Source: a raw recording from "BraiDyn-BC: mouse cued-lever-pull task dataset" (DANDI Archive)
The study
The authors imaged the dorsal cortex of head-fixed, water-restricted mice over 15 sessions of training to pull a lever with the right forelimb within 1 s of a tone and hold it for water.

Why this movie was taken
It is one excerpt of many, collected to relate cortex-wide activity to movement and learning; it was not chosen for its content. Awake female VGluT1-Cre::Ai162 mouse VG1-GC#87, 105 days old, training day 9 (13 of 348 trials rewarded). GCaMP6s in excitatory neurons reports population calcium, through intact skull. Olfactory bulbs top, visual cortex bottom, left hemisphere left. Left panel: blue-excited fluorescence, fixed contrast. Right panel: blue minus violet dF/F against each pixel's 25th percentile in the clip, -11.1% (black) to +40.0% (white); some blood-flow signal may remain on vessels. 0-59.4 s, 199 frames, 0.3 s each (9 raw frames averaged). Scale not recorded. Tones (0.2 s): 8.6 s (successful pull, water 8.9 s); 27.8 s (pull too short); missed at 3.8, 18.3, 23.0, 31.8, 36.5, 41.2, 47.4, 51.6, 56.1 s. Lever pulls: 8.8-9.5, 14.4, 28.0, 43.9 s. Licks: 8.9-9.4, 28.0-28.4 s. Load-sensor movement above average: mainly 8-10, 12-16, 28-30, 38-42, 44-46, 52-56 s.

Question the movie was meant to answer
Does cortical activity change around tones, pulls, licks or body movement, and if so where and when?

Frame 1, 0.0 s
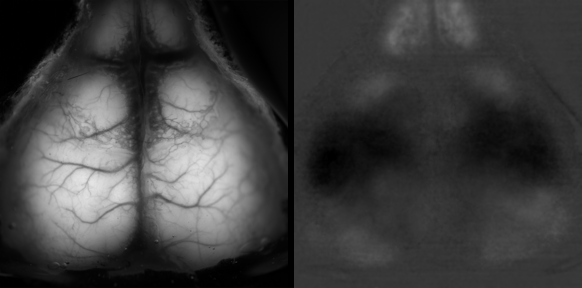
The system is the dorsal cortex of an awake, thirsty mouse, seen through intact skull from the olfactory bulbs to visual cortex. Its excitatory neurons express GCaMP6s, which brightens when spiking lets calcium in, so each pixel pools many cell bodies, dendrites and axons; the indicator's slow decay stretches brief firing over about a second. Frontal motor areas help drive the right forelimb and tongue, somatosensory areas receive touch and limb feedback, and callosal and thalamic connections couple the hemispheres. The experiment asks how this network responds to tones, pulls, licks and body movement. Only 13 of 348 trials were rewarded, yet the same mouse earned 85 of 149 on training day 5, so low engagement is likelier than not knowing the task.

At this moment, before any listed tone or pull, excitatory populations in the lateral and central somatosensory territory of both hemispheres are quiet, about 5-7% below their own 25th percentile. The olfactory bulbs are raised by a similar amount, perhaps through sniffing, while anterolateral frontal and posterior, probably visual, patches are only slightly up. The near-symmetry suggests a shared brain state, probably stillness with little sensory feedback, rather than a one-limb command. Residual blood-volume signal could contribute to the broad dip, which is at most about half as deep in the uncorrected fluorescence, although it does not follow the visible vessels.

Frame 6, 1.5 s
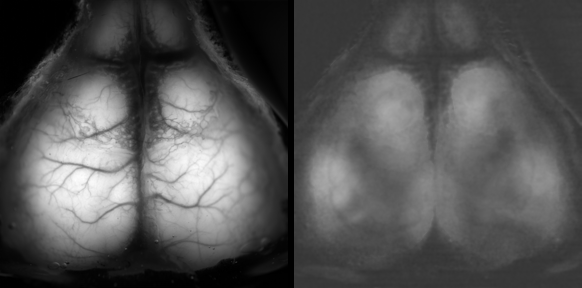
Frontal motor cortex and lateral, probably whisker, somatosensory cortex become active in both hemispheres, with no tone, pull, lick or listed body movement to account for it. The frontal populations rise first, by 0.3 s, sag briefly, then rise again by 0.9 s. The lateral patches strengthen from 0.9 s onward. The more medial territory between them, probably limb and trunk cortex, stays low until 1.2 s, and visual cortex dips before both recover by 1.5 s, when the midline retrosplenial strip is also raised.

In other mice, whisker motor cortex projects heavily to barrel cortex and whisking changes barrel-cortex firing [PMC10860602], so a small facial movement is a plausible but unrecorded cause; a spontaneous arousal fluctuation could also recruit both hemispheres this way. The olfactory bulbs dip only slightly, from about 6% to 3% above baseline, and remain a little raised. The same changes appear in the uncorrected fluorescence, so the blood-flow correction did not create this opening pattern.

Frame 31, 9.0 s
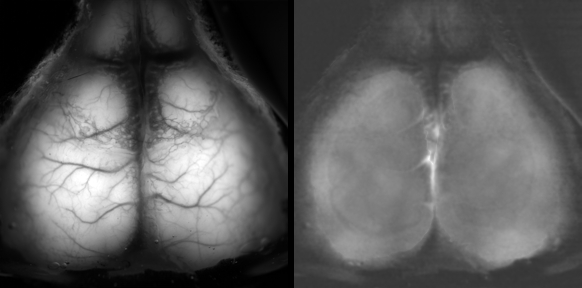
The cortex passes through three bilateral states before the pull. Excitatory activity becomes nearly dorsal-cortex-wide by 2.7 s. It then withdraws from posterior areas, so that by 5.4-6.6 s anterolateral frontal and somatosensory populations remain raised while visual cortex lies well below its baseline. The missed 3.8 s tone falls within this decline, and at 4.2 s barrel and visual populations rebound by about 8-11 percentage points, then sink again within about a second. A tone-evoked response is possible, but one small rebound cannot show it; disengagement or drowsiness could explain the wider decline.

By 7.8 s visual cortex has rebounded strongly, more on the right. This precedes the 8.6 s tone and the pull, so neither caused it; a rising arousal state or early unrecorded movement is plausible.

At 9.0 s, during pull, licking and water delivery, limb-trunk and posterior populations step up by about 10 points while anterolateral frontal activity starts to fall, leaving both hemispheres broadly active, with no focal left forelimb-motor peak. The sharp midline signal follows the sagittal sinus and its tributary veins. The sinus brightens by about half in the uncorrected fluorescence, far more than after violet subtraction, so it must brighten under both excitations; a brief loss of light-absorbing blood from the sinus fits this, not neuronal firing.

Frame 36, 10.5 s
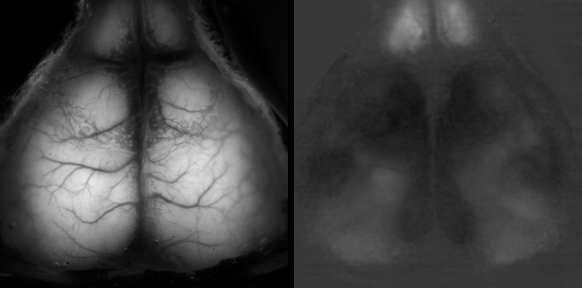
Somatosensory cortex stays engaged as the pull ends, while frontal excitatory populations fall silent. From 9.3 s an oblique band, probably limb and trunk cortex, emerges on both sides. By 9.9 s it stands out with posterior, probably visual, areas as the frontal signal fades. The lateral whisker territory stays lower. Limb and postural feedback plausibly drives this band. Its left medial patch is more compact, but bilateral activation argues against feedback from the right forelimb alone.

By 10.5 s medial frontal, lateral and retrosplenial cortex lie below baseline and the posterior areas are fading. Movement-related drive has probably ended, though a delayed blood-volume rise could deepen the dip. The midline vessel signal largely fades by 9.9 s, consistent with its link to movement.

The olfactory bulbs brighten from 9.3 s onward and stay high, perhaps from sniffing after reward. This bulb-high, cortex-low pattern resembles the opening of the clip.

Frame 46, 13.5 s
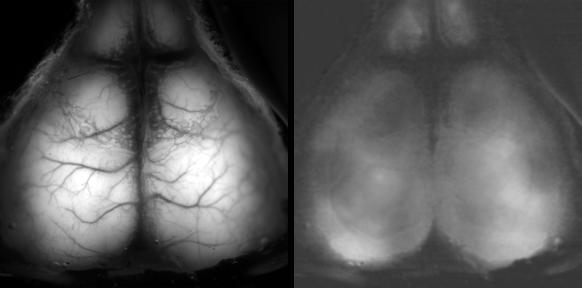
Excitatory activity collapses across both hemispheres, then rebuilds from front to back in two surges. By 11.4-11.7 s, after the pull and licking, frontal and somatosensory populations have sunk deepest below baseline, with visual cortex less so. This probably reflects a quiet, low-drive state, perhaps deepened by blood volume.

By 12.0 s anterior frontal cortex has rebounded on both sides while central somatosensory cortex stays low. So fast a reversal favours neuronal recruitment over slow blood flow. By 12.3 s most areas, including visual cortex, have joined; activity dips at 12.9 s and rises again from 13.2 s. By 13.5 s it spans most of the cortex, strongest in visual areas and the right somatosensory-parietal territory. Body movement is high for 12-14 s, but its 2 s averages cannot show whether it began before or after the cortical rebound. Frontal drive or arousal could start the movement, with limb feedback following; no tone, lick or pull explains it, and the next pull comes at 14.4 s.

The bulbs fade, then rise alongside the cortex, so their activity is not simply opposed to it. The midline sinus stays dark despite movement, weakening my movement-linked vessel explanation.

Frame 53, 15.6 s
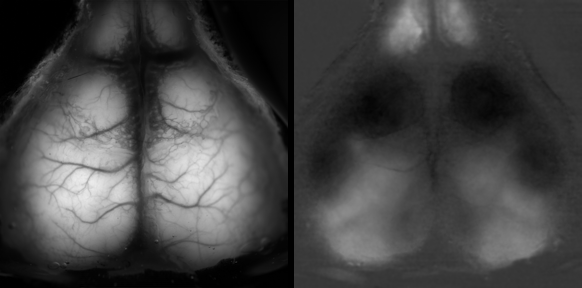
Somatosensory and posterior cortex are strongly recruited around an uncued pull while frontal excitatory populations withdraw. Activity concentrates in the oblique limb-trunk band and posterior, probably parietal and visual, areas from 13.8 s. The right side leads until 14.1 s; the left then overtakes it as the lever is pulled at 14.4 s, reaching about 39% against 31% in the oblique band by 14.7 s. Because the bilateral rise precedes the pull, the ongoing body movement, through limb and postural feedback or arousal, is its likelier driver, but feedback from the right forelimb could add the late left bias. No distinct left forelimb-motor peak accompanies it.

The band is still strong at 15.0 s, then fades over 0.6 s. Frontal cortex, already fading before the pull, drops well below baseline by 15.3 s, and lateral whisker cortex is back to about baseline by 15.6 s. Reduced drive or local inhibition could explain this, with blood volume perhaps deepening it.

The same posterior-high, frontal-low sequence followed the rewarded pull, so water and licking are not required. The bulbs also brighten here without reward, weakening my reward-sniffing suggestion.

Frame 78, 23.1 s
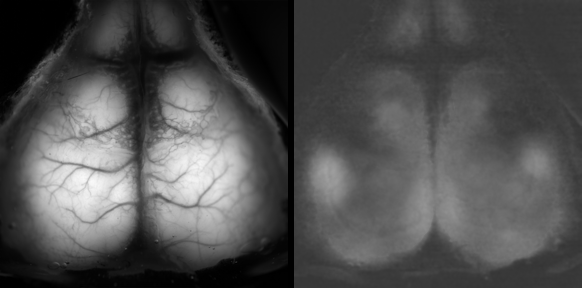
The cortex keeps cycling between frontal and posterior states without a listed pull, lick or major body movement, then engages a probable whisker network. Frontal and lateral populations stay deeply suppressed to 16.2 s, and activity is widespread again by 16.8 s. By 18.0 s it is confined to bilateral anterolateral frontal cortex while posterior areas fall below baseline, much as at 5.4-6.6 s. This precedes the missed 18.3 s tone, so the tone did not start it, but frontal activity then strengthens to about 17-19% at 18.6-18.9 s, with small limb-trunk and visual rises, before waning by 19.2 s; the tone could have contributed. A near-global rise follows at 20.1 s. Visual cortex and the bulbs are raised at 20.7 s and have faded by 21.9 s, so posterior activation does not require substantial body movement; spontaneous arousal changes are plausible.

The left lateral, probably barrel, patch rises from 22.5 s and the right matches it more weakly by 23.1 s, with medial frontal, probably whisker motor, and retrosplenial cortex raised. Unrecorded whisking would explain this combination. Because the left patch is nearly at full strength at 22.8 s, the 23.0 s tone did not start it, though it could have added to the right patch.

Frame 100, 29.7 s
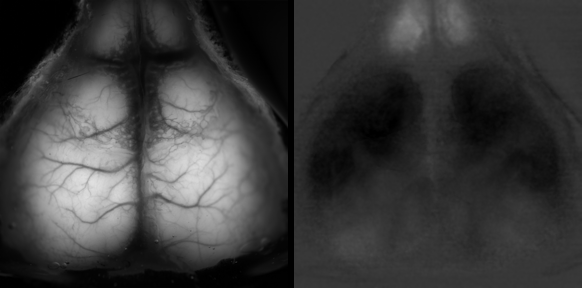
A lick-accompanied pull again shifts activity from frontal toward limb-trunk cortex, then deep frontal and lateral suppression follows. Beforehand, the probable barrel patches fade by 24.3 s. Frontal and lateral somatosensory populations then surge on both sides from 24.6 s, and visual cortex joins by 25.8 s, without a new tone or listed movement. Frontal activity is already waning at 27.6 s, when a left barrel patch reappears, so neither change was caused by the 27.8 s tone.

By 28.5 s, after the pull and licks, the oblique limb-trunk band is raised bilaterally and almost equally, which points to feedback from wider body movement more than from the right forelimb alone. The midline vessel signal returns as at 9.0 s, beginning at 27.9 s and brightening by about 70% in the uncorrected fluorescence at 28.2 s; again this fits a brief loss of blood from the sinus. It was absent around the lick-free 14.4 s pull, so licking or facial effort now seems likelier than body movement generally.

By 29.7 s frontal and lateral cortex fall far below baseline while the bulbs stay high, without reward. Movement is above average for the whole 28-30 s interval, so its ending cannot readily explain this trough; inhibition or delayed blood volume remain possible.

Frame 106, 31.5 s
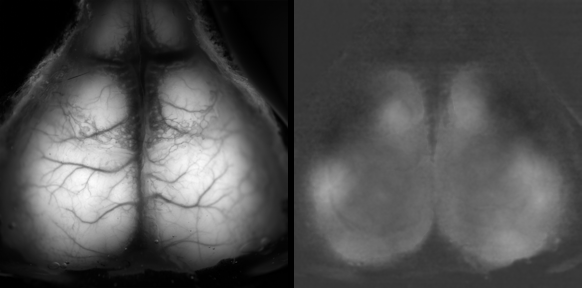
The cortex reaches its deepest trough, then a probable whisker network restarts it on both sides. Excitatory activity falls below baseline across both hemispheres by 30.3 s, lowest in frontal and somatosensory territory, around the end of listed movement. As at 11.4 s, this follows a pull with licking; reduced arousal or drive is plausible, with blood volume perhaps deepening it.

Anterior and medial frontal populations recover first, at 30.6 s, while central somatosensory cortex stays suppressed. By 30.9 s probable barrel cortex, medial frontal whisker motor cortex and the retrosplenial strip are raised, though limb-trunk and lateral visual territory remain low. Such a fast, selective reversal favours neuronal recruitment, probably by unrecorded whisking. The barrel patches peak at 31.2 s and soften by 31.5 s as visual cortex rises, more on the right.

All this precedes the 31.8 s tone, so the similar pattern at 23.1 s need not have been tone-triggered. The bulbs fade before the cortex rebounds.

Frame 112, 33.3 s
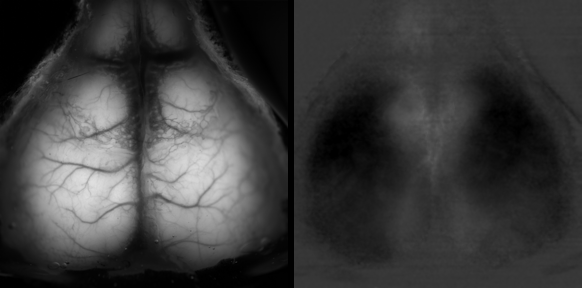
The cortex passes its activity from the probable whisker network to visual cortex, then drops into another bilateral trough, without a listed pull or lick. The visual rise, already under way before the 31.8 s missed tone, peaks by 31.8-32.1 s and is stronger on the right, while the left barrel patch and medial frontal populations soften. The tone could have added to this rise but did not start it; arousal or movement remains plausible, because body movement averages 1.0 over 32-34 s against 0.3 on either side.

The bulbs brighten modestly at 32.1 s and stay raised to 32.7 s as cortical activity fades. By 33.0-33.3 s anterolateral frontal and lateral somatosensory populations are deeply suppressed on both sides, but medial frontal cortex is spared and slightly raised again. Pulling and licking are therefore not required for such troughs; withdrawn drive, local inhibition or delayed blood volume could contribute.

The midline vessel signal returns at 31.8 s and peaks at 32.1 s, so my licking explanation is too narrow; a brief movement, perhaps provoked by the tone, could momentarily empty the sinus.

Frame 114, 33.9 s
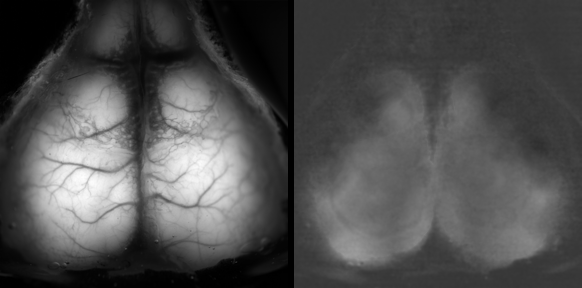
The cortex escapes the trough by replaying its probable whisker-to-visual sequence, now within 0.6 s. Medial frontal populations, spared and slightly raised at 33.3 s, strengthen by 33.6 s as compact barrel patches appear in both hemispheres and the retrosplenial strip rises weakly. A frontal whisking command followed by touch or self-motion feedback would fit that order, but whisking was not recorded, and in other mice silencing whisker motor input left whisking signals in barrel cortex intact [PMC10860602], so a shared thalamic or arousal drive is at least as likely.

By 33.9 s activity spreads through limb-trunk, parietal and visual cortex, strongest along the posterior visual margin, especially on the left. The barrel patches lose their contrast mainly because their surroundings catch up: their peaks hold at about 13-14%, while medial frontal cortex eases slightly. The apparent handover is therefore an expansion, not a fading of barrel cortex. Anterolateral frontal cortex is released from its deep suppression but barely excited.

No tone, pull or lick accompanies this third whisker-like pattern, so tones are unnecessary; an internal arousal rhythm or small movements are likelier. The bulbs again fade as the cortex rebounds.

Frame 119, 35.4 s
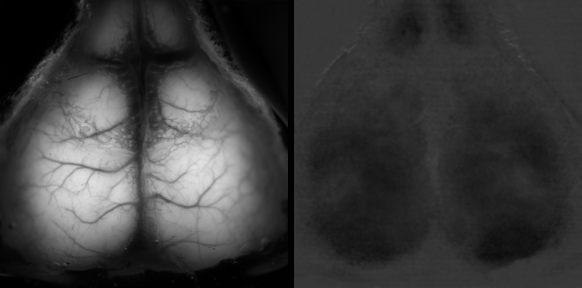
The probable whisker network fires once more, but this time its activity does not pass to visual cortex, and both hemispheres fall quiet. Excitatory activity has already withdrawn by 34.2 s from frontal and lateral cortex, lingering mainly along the posterior visual margin. Medial frontal populations and the left barrel patch re-emerge at 34.5 s, and the right barrel patch matches the left by 34.8 s. Meanwhile visual, parietal and retrosplenial cortex sink below baseline, so whisker activation need not recruit retrosplenial cortex or lead to visual cortex, as my replayed-sequence reading implied. Another brief whisking bout is plausible but unrecorded.

By 35.1 s anterolateral frontal cortex is suppressed and the barrel patches are fading; by 35.4 s nearly the whole dorsal cortex is low, deepest in visual areas, especially on the right. No listed event accompanies this, so reduced arousal or delayed blood volume could contribute. The bulbs darken too, unlike in several earlier troughs, so low cortical activity does not reliably bring high bulb signal.

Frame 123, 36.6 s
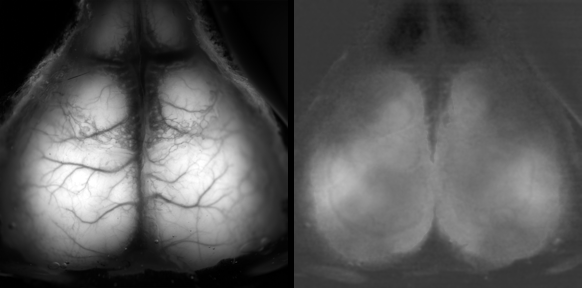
The probable whisker network restarts the cortex again, and this time excitatory activity spreads across nearly both hemispheres. Compact barrel patches, stronger on the left, and medial frontal populations emerge together by 35.7 s while visual cortex is still deeply suppressed. They soften at 36.0 s as retrosplenial and medial posterior cortex recover. By 36.3 s a left oblique band joins frontal to barrel cortex, and only lateral visual territory stays well below baseline. All this precedes the 36.5 s tone; unrecorded whisking or rising arousal remains plausible.

At 36.6 s the barrel patches are at their strongest and lateral visual cortex has jumped above baseline in one 0.3 s step, just as the missed tone sounds. The tone may have sharpened this last step, perhaps through arousal, but the ongoing rise could explain it alone. Anterolateral frontal cortex is recruited least, and no pull follows. The bulbs stay dark throughout, so they follow neither the cortical trough nor its rebound consistently.

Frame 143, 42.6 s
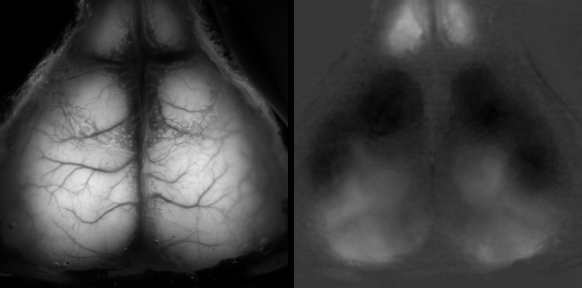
The limb-trunk band now activates very strongly during listed body movement with no pull or lick, so pulling and reward are not needed for the frontal-to-posterior handover. After the 36.5 s tone, activity spreads to visual cortex, peaking on the left at 37.2 s, as barrel activity fades by 37.5 s. By 38.7 s it is concentrated in bilateral anterolateral frontal cortex. Listed movement first rises above average in 38-40 s, but the same frontal pattern appeared without it at 18.0 s, so it is not a specific movement command.

Activity spreads widely by 39.6 s, strongest in right visual cortex. By 40.5 s the limb-trunk band and visual areas dominate while frontal activity drops to about baseline. The band peaks at 41.1-41.4 s, when the left hemisphere is the stronger side without any pull, so a left bias alone does not report use of the right forelimb. Limb and postural feedback, with arousal, plausibly sustains this. The band was already near its peak before the missed 41.2 s tone and is still strong at 41.7 s.

By 42.3-42.6 s the band is fading and frontal and lateral cortex are suppressed; the frontal dip is about half as deep in uncorrected fluorescence, so blood volume probably exaggerates it. Frontal decline began before the tone; withdrawn drive or inhibition could contribute. The bulbs, bright from 39.9 s, stay high.

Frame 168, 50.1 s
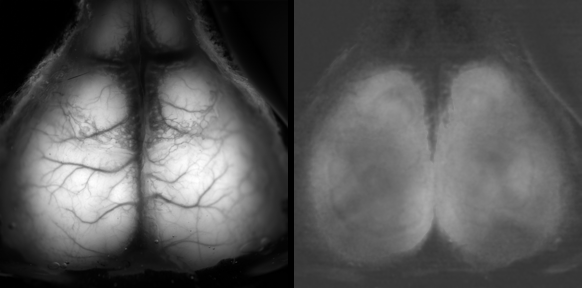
The cortex sinks into another deep trough, runs a frontal-to-posterior cycle around an uncued, lick-free pull, then alternates between a frontal state and near-global activation without listed movement. Frontal and somatosensory populations are deepest at 43.2-43.5 s. At 43.8 s, as the 43.9 s pull begins, anterior frontal populations have recovered to slightly above baseline on both sides while somatosensory and visual cortex remain suppressed. This could be pull preparation, but frontal cortex also led recovery at 30.6 s without a pull. By 44.1 s nearly all areas jump by about 10 points, and by 44.4-44.7 s the limb-trunk band and posterior areas are modestly and almost equally raised in both hemispheres, again consistent with limb and postural feedback. They fade by 45.3 s while the bulbs stay bright. The sinus signal flashes at 44.1 s although no lick is recorded, so licking is not needed for it; a brief strain or movement at pull onset is likelier.

After a second, shallower trough at 45.6 s, anterolateral frontal cortex surges by 46.2 s while posterior cortex falls below baseline, supporting a resting network state over a movement command. At 47.7 s posterior and retrosplenial populations join in one 0.3 s step just after the missed 47.4 s tone, making activity nearly cortex-wide, and it contracts toward frontal cortex by 48.9 s. A second global rise at 50.1 s, strong in retrosplenial cortex, has no fresh tone. The tone could have triggered the first; spontaneous arousal could explain both. The bulbs have dimmed.

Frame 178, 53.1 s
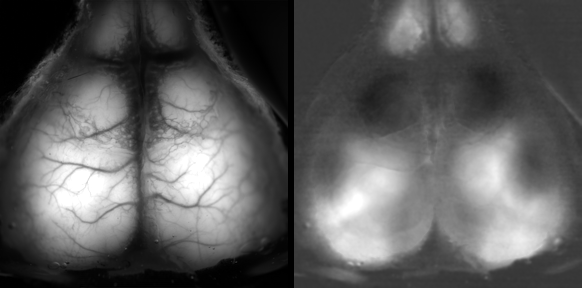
Visual cortex starts another posterior handover, and limb-trunk and parietal populations then become as active as in the earlier movement-related episodes at 14.7 and 41.4 s, with no pull or lick. Posterior visual areas brighten on both sides by 50.7 s, before the 51.6 s missed tone and before the strong movement averaged over 52-54 s, although movement was already slightly above rest in 50-52 s. The tone adds no clear step. By 51.3-51.6 s activity is spreading forward as frontal populations fade. The limb-trunk band stands out by 52.2 s and strengthens to 53.1 s, with a compact left peak at its posterolateral end, probably at the parietal-visual border. The right band is stronger than before, so this episode is more symmetric. Raw fluorescence brightens there too, so the correction alone did not create it. Arousal could begin the rise, with limb and postural feedback then sustaining it.

Anterolateral frontal cortex lies slightly below baseline at 53.1 s while movement continues. In uncorrected fluorescence it sits at about its own 25th percentile, so it is quiet, but much of the apparent suppression comes from the blood-flow correction. Lateral whisker territory stays well below the band. Withdrawn drive or inhibition is plausible. The bulbs brighten from 51.6 s, alongside the handover.

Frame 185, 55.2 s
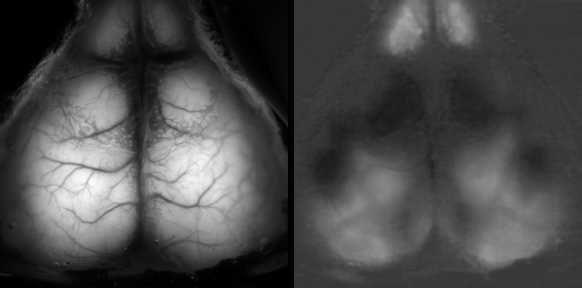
The limb-trunk and posterior activation holds for about a second, then loses much of its strength. The left posterolateral peak shrinks first, from 53.4 s, while the right band stays strong through 54.0 s. By 54.6 s excitatory activity has dropped in both hemispheres, then levels off as weaker limb-trunk and visual patches that persist to 55.2 s. Average body movement falls only from 3.3 to 2.6 between the 52-54 and 54-56 s intervals, but such coarse averages cannot show whether movement was easing at the same moment. Less vigorous movement, adaptation or falling arousal could explain the drop.

Suppression meanwhile moves within frontal cortex, from anterolateral toward more medial territory on both sides, as the anterolateral margin eases toward baseline. Probable barrel cortex falls toward its baseline, first on the left, and stands out as a compact low patch on both sides by 55.2 s. Medial frontal and barrel populations thus fall together as they earlier rose together, consistent with a coupled whisker network, perhaps during reduced whisking or inhibition. No new tone, pull or lick accompanies this. The bulbs stay bright throughout, peaking around 54.0 s.

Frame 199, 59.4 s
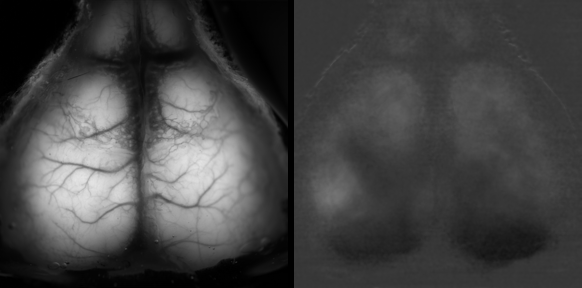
As listed movement ends, the cortex hands activity from limb-trunk and posterior areas back to anterolateral frontal cortex, then re-engages the probable whisker network. By 55.8 s anterolateral frontal populations have surged on both sides while medial frontal, barrel and retrosplenial cortex are suppressed. This precedes the missed 56.1 s tone, so the tone did not start it. At 56.4 s, just after the tone, those suppressed areas and the limb-trunk and visual territories rise together by about 5-10 points in one 0.3 s step, while frontal activity stays unchanged. A brief tone-evoked or arousal response is possible. The raised lateral margin persists at 56.7 s, then activity weakens by 57.0-57.3 s as somatosensory and visual areas fall below baseline. As at 46.2 s, the frontal state fits a resting network better than a movement command.

By 57.9 s medial frontal and visual cortex have recovered while barrel cortex stays low, so the whisker-network coupling I inferred at 55.2 s is loose. Medial frontal cortex strengthens at 58.2 s, and barrel patches, stronger on the left, and retrosplenial cortex peak within broad activation at 58.5 s, perhaps through unrecorded whisking. At 59.4 s the left barrel patch and frontal cortex remain raised, but visual cortex is well below baseline. The bulbs dimmed from 55.8 to 56.7 s, around the end of movement.

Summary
The movie shows excitatory populations across both hemispheres switching among a few shared, mostly bilateral states. Callosal, thalamic and arousal inputs probably coordinate them. GCaMP6s reports pooled calcium, with possible residual blood-volume signal.

In one state, anterolateral frontal cortex is active while posterior cortex falls (5.4-6.6, 18.0, 46.2 s). In another, the probable limb-trunk band and visual-parietal areas are active while frontal cortex wanes. This follows or accompanies body movement (9.9, 13.8-15.0, 28.5, 40.5-42.0, 44.4-44.7, 52.2-54.0 s), and limb and postural feedback plausibly sustains it. A third, probably whisker-related, state joins medial frontal and barrel cortex (23.1, 30.9, 33.6, 34.8, 35.7, 58.5 s). Between these come near-global rises (2.7, 47.7, 50.1 s) and deep troughs (11.4, 30.3, 33.3, 35.4, 43.5 s), often without a listed event. By 59.4 s frontal and left barrel cortex are raised, while visual cortex is suppressed.

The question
The movie answers partly. Body movement has the clearest association: across its 2 s averages, limb-trunk, visual and olfactory-bulb signals rise with it (correlations about 0.7-0.8), while anterolateral frontal activity tends to fall (about -0.4). These averages are too coarse to show which comes first. Pulls at 8.8, 14.4, 28.0 and 43.9 s give no distinct left forelimb-motor peak; the left limb-trunk band overtakes the right at the 14.4 s pull, but a left bias also occurs at 41.4 s without one. Licks occur only with two pulls, so they cannot be separated. Tones show a small, inconsistent association: posterior activity steps up within about 0.6 s after 7 of 11 (clearest at 36.6, 47.7 and 56.4 s), averaging about 4 points, which only about 1% of time-shifted tone trains matched; frontal cortex does not follow. Two of the seven also had pulls, and the rise had often begun already. In other mice, sound-evoked visual-cortex activity is predicted by small sound-triggered body movements [PMC9905016], so this need not be auditory input. One rewarded trial says nothing about learning. Averaging many trials, with finely timed movement regressed out, is needed.

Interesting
1. Medial frontal and barrel cortex repeatedly activate together, often stronger on the left, without listed events. This could be unrecorded whisking or an internal rhythm. I am fairly sure of the pattern, unsure of the cause. Whisker video aligned to calcium, then whisker trimming or facial-nerve block, would test it.

2. Frontal cortex goes quiet during and just after movement (15.6, 42.3, 53.1 s). At 15.6 and 42.3 s it also falls in uncorrected fluorescence, though only about half as deeply; at 53.1 s it merely sits near baseline there. Local inhibition or withdrawn thalamic drive might contribute, but blood volume exaggerates the dip. I am moderately sure that neurons contribute at the first two times. Imaging interneurons, recording spikes and imaging GFP-control mice could separate these.

3. The sagittal sinus flashes at 9.0, 28.2, 32.1 and 44.1 s, with and without licking, but not during the sustained movement at 14.4 or 41 s. It brightens strongly before correction, so a brief loss of blood from the sinus, perhaps from straining or a startle-like movement, is likelier than neuronal signal. I am fairly sure it is vascular, unsure of the trigger. Comparing blue and violet channels separately, with body video and respiration, would test this and would also show how much of the bulb signal, which follows movement, is vascular.

